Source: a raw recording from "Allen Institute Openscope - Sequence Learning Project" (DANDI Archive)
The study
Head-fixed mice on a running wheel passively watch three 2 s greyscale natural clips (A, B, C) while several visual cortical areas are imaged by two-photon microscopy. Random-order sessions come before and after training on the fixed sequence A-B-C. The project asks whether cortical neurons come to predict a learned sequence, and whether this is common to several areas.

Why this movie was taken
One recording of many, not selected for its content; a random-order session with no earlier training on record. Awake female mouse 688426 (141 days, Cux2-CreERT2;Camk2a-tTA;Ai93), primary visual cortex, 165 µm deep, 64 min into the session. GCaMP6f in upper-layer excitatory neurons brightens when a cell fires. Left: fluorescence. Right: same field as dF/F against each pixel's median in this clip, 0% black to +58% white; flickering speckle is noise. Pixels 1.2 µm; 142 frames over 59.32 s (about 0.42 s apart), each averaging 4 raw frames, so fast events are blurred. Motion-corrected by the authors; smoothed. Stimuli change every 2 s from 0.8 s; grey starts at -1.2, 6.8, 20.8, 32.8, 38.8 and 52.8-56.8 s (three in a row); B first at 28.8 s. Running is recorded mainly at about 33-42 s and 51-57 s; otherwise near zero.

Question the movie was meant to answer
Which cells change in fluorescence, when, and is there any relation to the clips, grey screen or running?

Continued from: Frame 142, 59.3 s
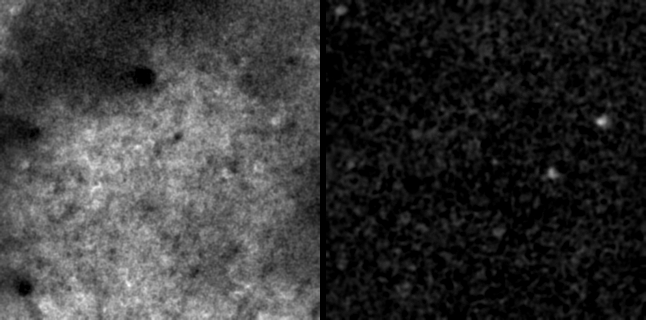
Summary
Upper-layer excitatory neurons in visual cortex combine visual drive, recurrent excitation and local inhibition. Spiking admits calcium, which GCaMP6f reports with a decay of several hundred milliseconds. Throughout the movie the layer fired sparsely, in short bursts passing between small groups of cells, but many of these groups returned with the same stimulus. One neuron fired 1.7 to 2.2 s after the start of all five complete showings of B (30.7, 37.0, 42.9, 45.0, 46.7 s) and at no other time. The diffuse signal, probably neuropil, also rose in every B. During C, one soma often signalled after about 1 s (11.8, 17.7, 26.1, 32.0, 48.0 s), and a larger set recurred at 37.4 to 38.3 s and 51.7 to 52.2 s. In grey with the mouse still, cells on the border of the shadow fired (8.0, 22.3, 58.5 s). In grey with the mouse running, a neighbouring pair fired at 33.2 s and one of them again from 53.0 s, and two well-separated cells fired together at 39.5 and 55.5 s. The layer was almost silent by 59.3 s.

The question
The movie answers this for the clips and partly for grey and running. Cells brighten when their clip reaches a particular moment: the pattern in each two-second window, compared with other windows, matched the right stimulus in 26 of 28 cases, against about 7 expected by chance. The match is clearest for B and C. A was shown six times with weaker activity, and its field-edge cell (9.7, 13.9 s) also fired in C. Onsets alone recruit few cells, because most responses come later in a clip. Cells also fire in grey, so clips are not required. Patterns in running greys tended to resemble one another, and those in the two fully recorded still greys did too, while the two kinds did not resemble each other. Running thus seems to change which cells fire without broad recruitment, but there are only two runs. Movement explains little: recurring cells stayed in place and tissue texture was steady, except briefly at 56.0 s. Nothing here tests sequence learning.

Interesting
First, the late-B neuron fired in five of five showings, running or still, while other B cells came and went. This could mean that it detects a feature in B's last images; I am fairly sure of the clip link, because no other clip drove it. In other V1 recordings, movie responses are similarly brief and well timed (PMC8397750). Shuffling B's frames, or cutting B short, would show which images matter and whether the clip's ending does.

Second, grey recruited different cells at rest and during running. The isolated neuron and the shadow-border cell active at 0.0 s returned together at 58.1 s, whereas the running greys shared others. Arousal could select between ensembles, or grey may follow different recent clips. The matches in position are convincing, but the number of greys is small. Many long greys with pupil and speed recorded would test this.

Third, the C group was weak in most early showings and strong at 36.8, 48.8 and 50.8 s. Running was recorded in the first and last of these but not at 48.8 s, so slow changes in arousal or gain may matter. I am moderately confident, since amplitudes saturate. Repeating C through running and rest would separate state from elapsed time.

